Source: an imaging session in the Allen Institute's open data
# When the world slides forward: a still mouse nudges her wheel, and few cortical cells single out a moving patch

This mouse had no task and hardly ran. Yet when a wide field of dots drifted from behind her towards her nose, she nudged her running wheel forward on four resting trials in five, typically by less than a millimetre. Her pupil stayed wider too. The same motion nearly silenced a train of sharp, possibly epileptiform discharges in one of the four cortical areas imaged.

Among the other three, primary visual cortex followed the directions of both a small moving patch and its background, while the sites in two higher areas followed mainly the background's. Cells that singled out a patch moving against its background were rare, about one in a hundred, although two of them were among the most strongly driven cells in the recording.

## The system and the experiment

Motion on the retina has two sources. An animal's own movement shifts the whole image, and a moving object shifts a small part of it. The first is useful for steadying the eyes and body, the second for finding food and predators. In mice, direction-selective cells in the retina feed brainstem reflexes, the superior colliculus and, through the thalamus, primary visual cortex (V1). V1 in turn supplies higher areas, including the lateromedial (LM), posteromedial (PM) and rostrolateral (RL) areas.

Here, excitatory neurons of layer 2/3 carried the calcium indicator GCaMP6f in a 20-week-old female mouse. Two-photon imaging followed all four areas at once for 69 minutes, each at two depths between 123 and 241 µm. There were 210 cells in V1, 131 in LM, 134 in PM and 212 in RL; about four may appear at both depths. Responses are given as the percentage rise in fluorescence (ΔF/F). Neuropil means the mesh of axons and dendrites between the cell bodies.

After receptive-field mapping, drifting gratings and blank screens, the mouse saw 2,024 one-second displays of bright dots on black, half a second apart. The dots filled a central patch roughly 25° wide, or the whole screen as one uniform field, or patch and background moved in different directions. Either all of the dots or 60% of them moved together, and on a few trials none did. Directions are named on the assumption of the usual layout, with the screen facing the right eye (Millman et al., 2020). The mouse moved the wheel faster than 1 cm/s for only 3% of the session, so this is mostly a portrait of resting cortex.

## 1. Back-to-front flow moves the body and keeps the pupil wider

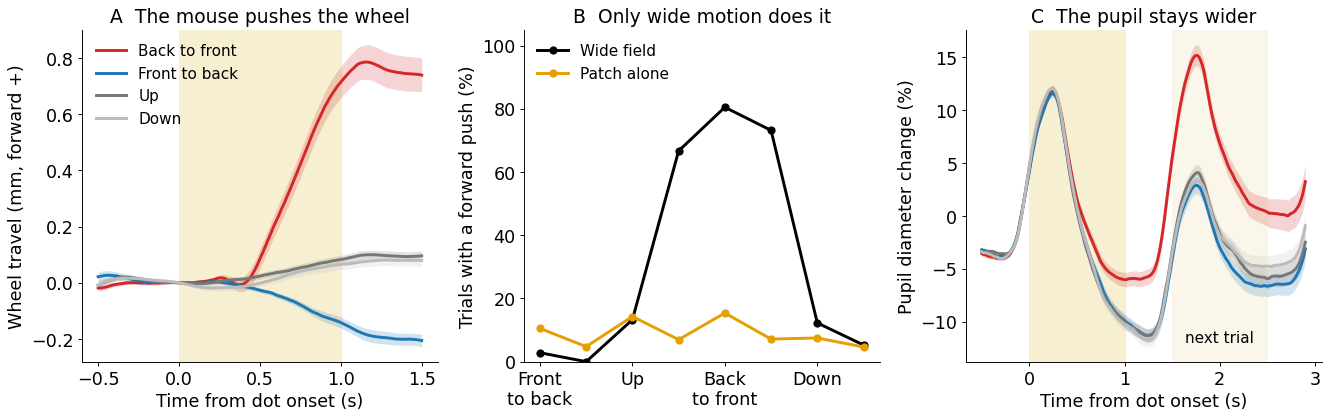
*Wheel and pupil in the resting mouse, sorted by the direction of motion. Yellow marks the dots; bands are standard errors. The pupil constricts to each wide display and reopens in darkness.*

Wide back-to-front flow drew a forward push of more than 0.25 mm on 80% of 287 resting trials. Vertical flow did so on 13% of trials and front-to-back flow on 3%. Front-to-back flow instead drew a backward movement on 26%. Back-to-front flow first stirred the wheel, in either direction, 0.2 to 0.25 s after the dots appeared. The forward push began at about 0.4 s, averaged 0.8 mm, and ended shortly after they vanished.

It behaved like a reflex to global motion. It occurred on 89% of trials when all dots moved together, 73% when 60% did, and 11% when the dots had no common direction. The patch alone, moving back to front, managed only 15%. The push did not wear off, occurring on 69% of trials in the first quarter of the dot presentation and 83% in the last. It did shrink on immediate repetition, from a median of 0.76 mm to 0.27 mm.

The same flow roused the animal. At 1.5 to 2 s after onset, the pupil was about 10% wider than after other directions, although the displays should have been equally bright. Of 29 larger wheel movements during the dots, 22 began in trials with a back-to-front component, which made up only 22% of trials. Nearly all opened with a backward lurch, as did her other large movements. The eye drifted slightly with the background in all four directions, as expected of the optokinetic reflex that stabilises gaze.

Back-to-front flow is what an animal sees when it slips backwards, and a forward push would correct such a slip. A postural reflex is therefore a reasonable guess. Brainstem nuclei that drive optokinetic eye movements are known to favour this direction (Liu et al., 2023), which makes them a candidate source. A startle is also possible, as is an attempted turn, since the flow lay on one side only. The size of the push did not predict the size of the dilation (correlation −0.05).

## 2. Cortex registers the direction as the mouse reacts but does not favour it

About a third of a second after onset, the cells of V1, LM and PM together distinguished the two horizontal directions on 82% of held-out trials. At 0.2 s, when the wheel was beginning to stir, they managed only 61%. Calcium lags firing, so the order is uncertain, but nothing here shows that cortex leads the movement.

Nor did these cells match the lopsidedness of the behaviour. Among 179 tuned to the background, 27% preferred back-to-front flow, close to the quarter expected from four directions. LM responded least to it, at 2.0% against 3.7% for downward flow.

Cortical activity also said little about how hard the mouse would push. V1 activity in the half second before the dots predicted push size with a correlation of 0.23, and the first 0.3 s of the LM response with 0.19. Both beat chance, but the six other combinations of area and time did not. These weak links could reflect posture or alertness. The directional bias may arise below the cortex, or in deeper cortical layers that were not imaged.

## 3. V1 carries both directions, while LM and PM mainly carry the background's

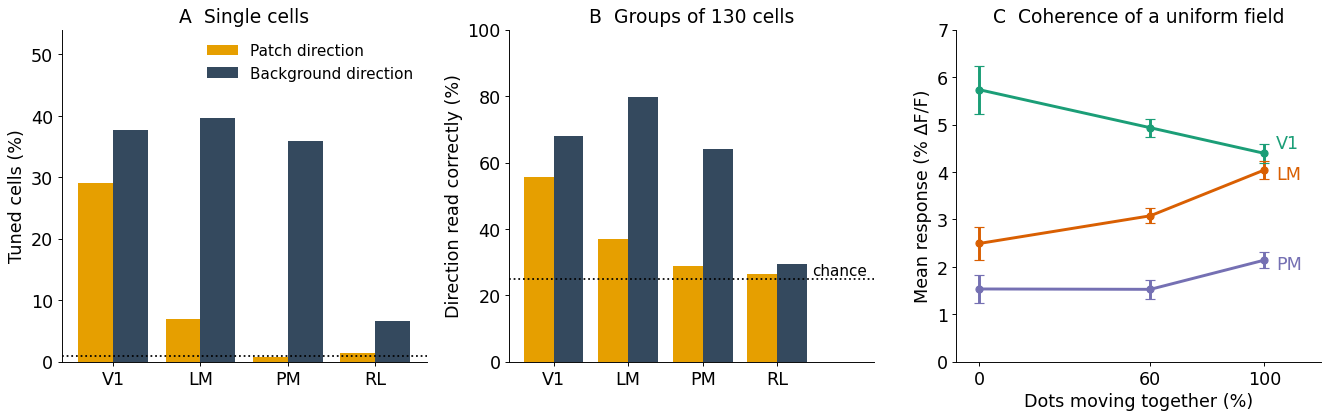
*A and B: direction signals when patch and background moved differently; dotted lines mark chance. C: mean response as more of the dots move together.*

Compared with the dark gaps between displays, a uniform field of dots excited 75% of V1 cells, 78% of LM cells and 59% of PM cells. PM's figure fell to 25% when only distinct calcium transients counted. When patch and background moved differently, the three areas had similar shares of cells tuned to background direction: 38% in V1, 40% in LM and 36% in PM. Tuning to the patch separated them. It appeared in 29% of V1 cells, 7% of LM cells and a single PM cell, which is the chance level.

Equal groups of 130 cells gave the same picture. V1 identified which of four directions the patch had taken on 56% of trials, LM on 37% and PM on 29%, where guessing gives 25%. For the background, LM led with 80%, ahead of V1 at 68% and PM at 64%. These signals were not simply by-products of the push. Upward and downward backgrounds had the same effect on wheel and pupil, yet LM told them apart on 94% of trials. Most tuning also survived discounting the surrounding neuropil.

Position explains part of the difference. Receptive fields, the parts of the screen to which cells respond, lay a median 13° from the patch centre in V1, 18° in LM and 25° in PM. PM was largely looking elsewhere, so its blindness to patch direction means little, although the patch alone raised its activity as much as a uniform field did. LM is harder to explain away. Among cells with fields within 20° of the centre, 24 of 70 in V1 were tuned to the patch, against 1 of 33 in LM.

LM also responded more as the dots agreed more, rising from 2.5% for incoherent motion to 4.0% for a fully coherent field. V1 showed no such rise and, if anything, fell. A conflicting patch brought LM back to 3.0%. Its cells probably pool direction signals over a wide region, so that the patch weakens their response but the background dominates their tuning. Sensitivity to coherent motion is known to differ between mouse visual areas and across the visual field (Sit and Goard, 2020), so one site per area cannot establish a general ranking.

These preferences held over the 51 minutes of dots. Of 87 cells tuned to the background in the first half, 75% had the same best direction in the second. Alternate trials agreed for 77%, so noise accounts for nearly all the apparent change. Mean responses did not fade.

## 4. The background suppresses some V1 cells whichever way it moves

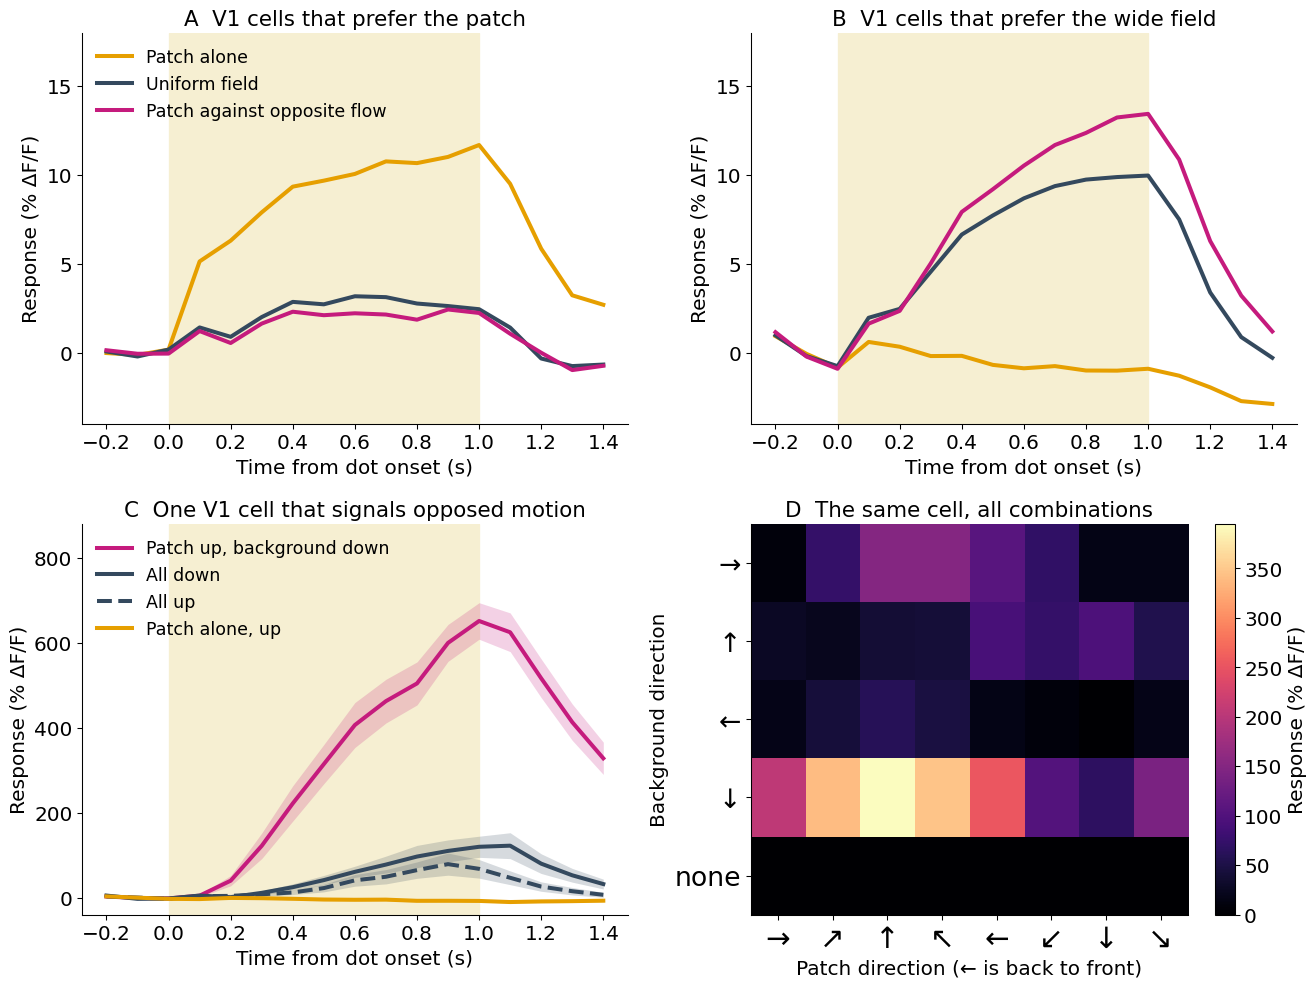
*A and B: two groups of V1 cells, shown on trials not used to choose them. C and D: the clearest cell selective for opposed motion.*

V1 contained two contrasting groups. Thirty-six cells (17%) responded more to the patch alone than to a uniform field, and 88 (42%) did the reverse. The patch-preferring cells gave 9.7% to the patch and only 2.4% once the background was filled in, a loss of three quarters. The field-preferring cells gave 7.7% to the uniform field and essentially nothing to the patch. Their receptive fields lay somewhat further from the centre, at a median of 15° against 9°, so many may simply have needed dots outside the patch.

If the suppression served to discount self-motion, a background moving opposite to the patch should relieve it. Excitatory cells in the superficial superior colliculus behave that way: a matching surround suppresses them and an opposing one boosts them (Barchini et al., 2018). These V1 cells got no relief. Against an opposing background they gave 1.8%. Likewise, only about half of the patch-tuned V1 cells answered their best direction more strongly against an opposing background than within a uniform field.

One likely mechanism is inhibition that pools over all directions. Somatostatin interneurons are known to contribute to surround suppression in mouse V1, which is strongest in stationary animals (discussed by Ayaz et al., 2013). Here the suppression was already present in the first 0.1 to 0.2 s, and the wide field added much light. Some of it may therefore be inherited from retina and thalamus.

## 5. A few cells respond to a particular conflict of motions

Seven of the 687 cells, six in V1 and one in LM, responded reliably more to a particular pairing of patch and background than to the patch alone or to either direction as a uniform field. Chance produced at most two. The count is approximate, and paired displays also contained a border at which dots vanished, which uniform fields lacked.

The clearest was a V1 cell at 123 µm. An upward patch on a downward background raised its fluorescence by an average of 395%. Uniform downward motion gave 67%, uniform upward motion 39%, and the upward patch alone nothing. Its preferred pairing produced a large response on 41 of 44 trials, while the neuropil around it rose by only 9%. Swapping the two directions cut the response to a quarter. The cell thus reported one specific arrangement of motions far better than conflict in general.

This cell and one other in the same plane dominated the population average. V1 as a whole responded 17% more to opposed motion than to uniform motion, and without these two cells the difference vanished. They also account for the gap between the upper curves in panel B. Pooling the area would have suggested a preference most cells lacked.

Such a cell need not be complicated. Adding a patch input to a differently tuned background input and applying a threshold explained 39% of its trial-to-trial variance, close to the 42% explained by knowing each pairing's average. A plausible guess is that it straddles the patch border and receives upward-tuned input from one side and downward-tuned input from the other.

## 6. Resting V1 barely answers full-screen gratings, and movement lifts its activity

Full-screen gratings did surprisingly little. Averaged over directions, they excited 4 of 210 V1 cells, whereas the same number of dot trials excited about 97. That contrast flatters the dots, because V1 fell unusually quiet in the dark gaps between them. Measured against the same blank grey screen, gratings raised inferred firing in 5 cells and dots in about 32. Some 17 cells were tuned to grating direction, but V1's overall firing during gratings was about 60% of its level on grey. During wide dots it was twice that level.

A screen-filling grating probably recruits as much inhibition as excitation in a resting animal. The gratings also came earlier, however, and on grey rather than black.

Bouts of movement changed the state of the cortex. Nineteen lasted more than two seconds, with a median of eight, and they mixed slow forward travel with rocking. The pupil widened by about two thirds. During the dots, mean V1 activity rose from 4.6% to 13.1%, LM from 2.7% to 4.5% and PM from 3.5% to 4.3%. Much of the V1 rise persisted between displays. In five bouts before the dots, V1 and LM rose alike, from about 3% to 7–8%. A 3–5 Hz flutter in the resting neuropil lost more than three quarters of its power during movement.

No area ramped up in the second before a bout. While the mouse stayed still, V1 responses were also nearly identical across small and large pupils, at 4.9% to 5.3%. The boost thus seems tied to the active state. Neuromodulatory and motor-related inputs are the usual explanation, although during bouts the eye also shifted and admitted more light.

## 7. The RL site largely ignores the screen and produces sharp discharges

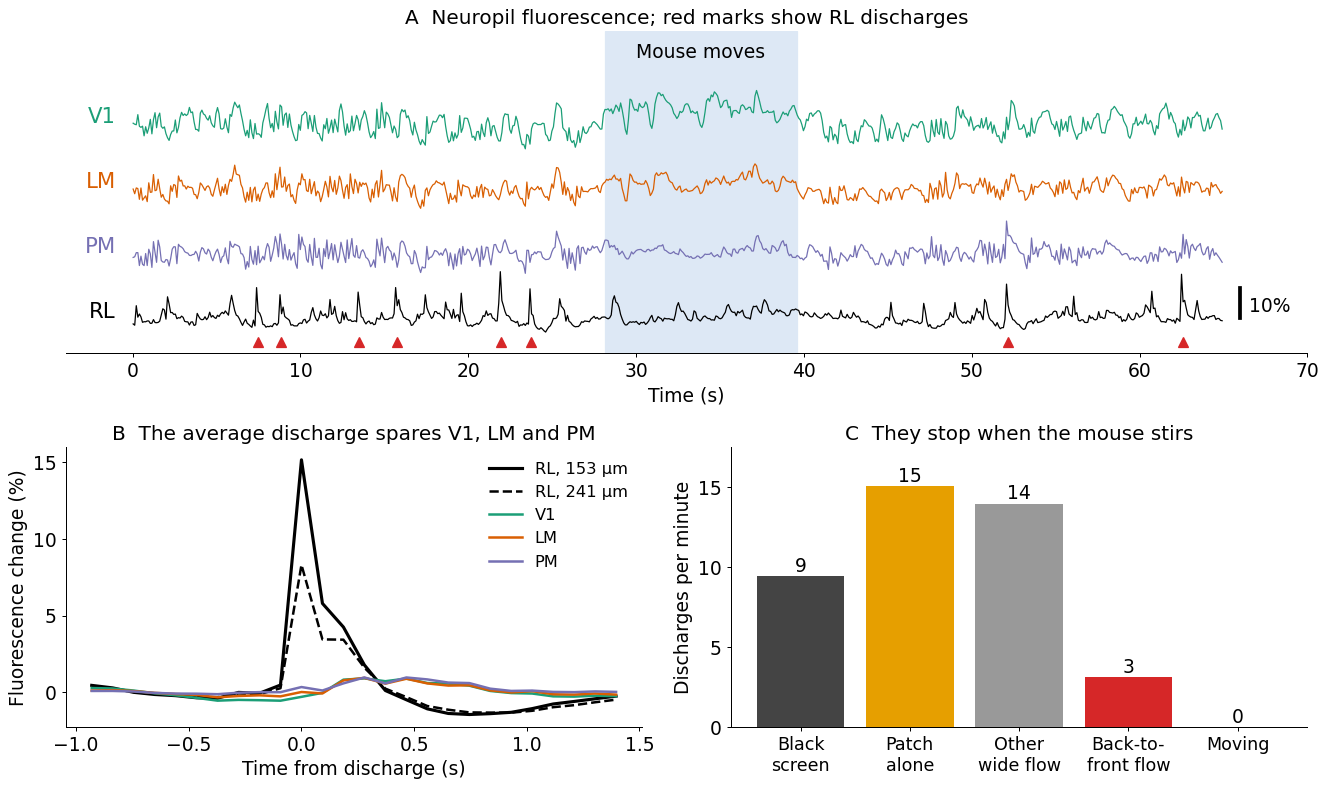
*A: about a minute of neuropil activity in the four areas. B: the average discharge. C: discharge rate in different conditions, omitting the first moments of each dot display.*

RL is usually counted among the motion-sensitive areas, but this site was almost unresponsive. Uniform dots weakly excited between 1 and 14 of its 212 cells, depending on the measure, and only 4 had a detectable receptive field. Fourteen appeared tuned to background direction, yet only one did so when back-to-front trials and movement bouts were set aside. Their apparent tuning probably reflected the mouse's reaction. The cells did produce large calcium transients. The site may represent space beyond the screen, or lie at the border with somatosensory cortex.

Its most striking activity was spontaneous. About 11 times a minute, 780 times in all, the neuropil of the whole field flashed by more than 10% for roughly 0.14 s. The average flash reached 15% at 153 µm and 8% at 241 µm, while the other three areas changed by about 1% on average. Cell bodies took only a modest part: 11% were active around a discharge, against 5% at random moments. The events continued on a black screen, which excludes stray stimulus light. Their confinement to one area argues against brain movement.

The discharges depended on state. None occurred in 148 s of sustained movement, where 28 would have been expected. From about 0.3 s after its onset, back-to-front flow alone cut their rate to 3 per minute, against 14 for other directions.

They resemble the epileptiform events described in some GCaMP6 transgenic mice, including one of five animals of this genotype (Steinmetz et al., 2017). Those events are brief, recur 6 to 30 times a minute, and are largest in somatosensory, motor and frontal cortex, often sparing visual cortex. RL, the most anterior site here, could be catching their edge through incoming axons.

That diagnosis remains a guess without an electrical recording. The flashes graded smoothly into smaller events instead of forming a separate class. They arose out of stillness but came with an eyelid narrowing of about 0.4% and a backward wheel jerk averaging 0.05 mm, so a bodily twitch might either follow from or cause them. V1's responses were unchanged on trials containing a discharge, but this RL site should not be taken as typical of the area.

## What this mouse shows

In this one resting animal, the background, which filled nearly all the screen, dominated. It moved the eye and the body, drove direction-tuned cells in three areas, and suppressed the V1 cells that preferred a small patch. The patch's direction survived mainly in V1, and an explicit signal for its conflict with the background rested on a handful of cells. Whether that signal spreads when a mouse runs, and makes its own background flow, is beyond this session. A still mouse, however, is not necessarily passive: a single direction of motion changed her movements, her pupil and the activity of cortex that otherwise ignored the screen.

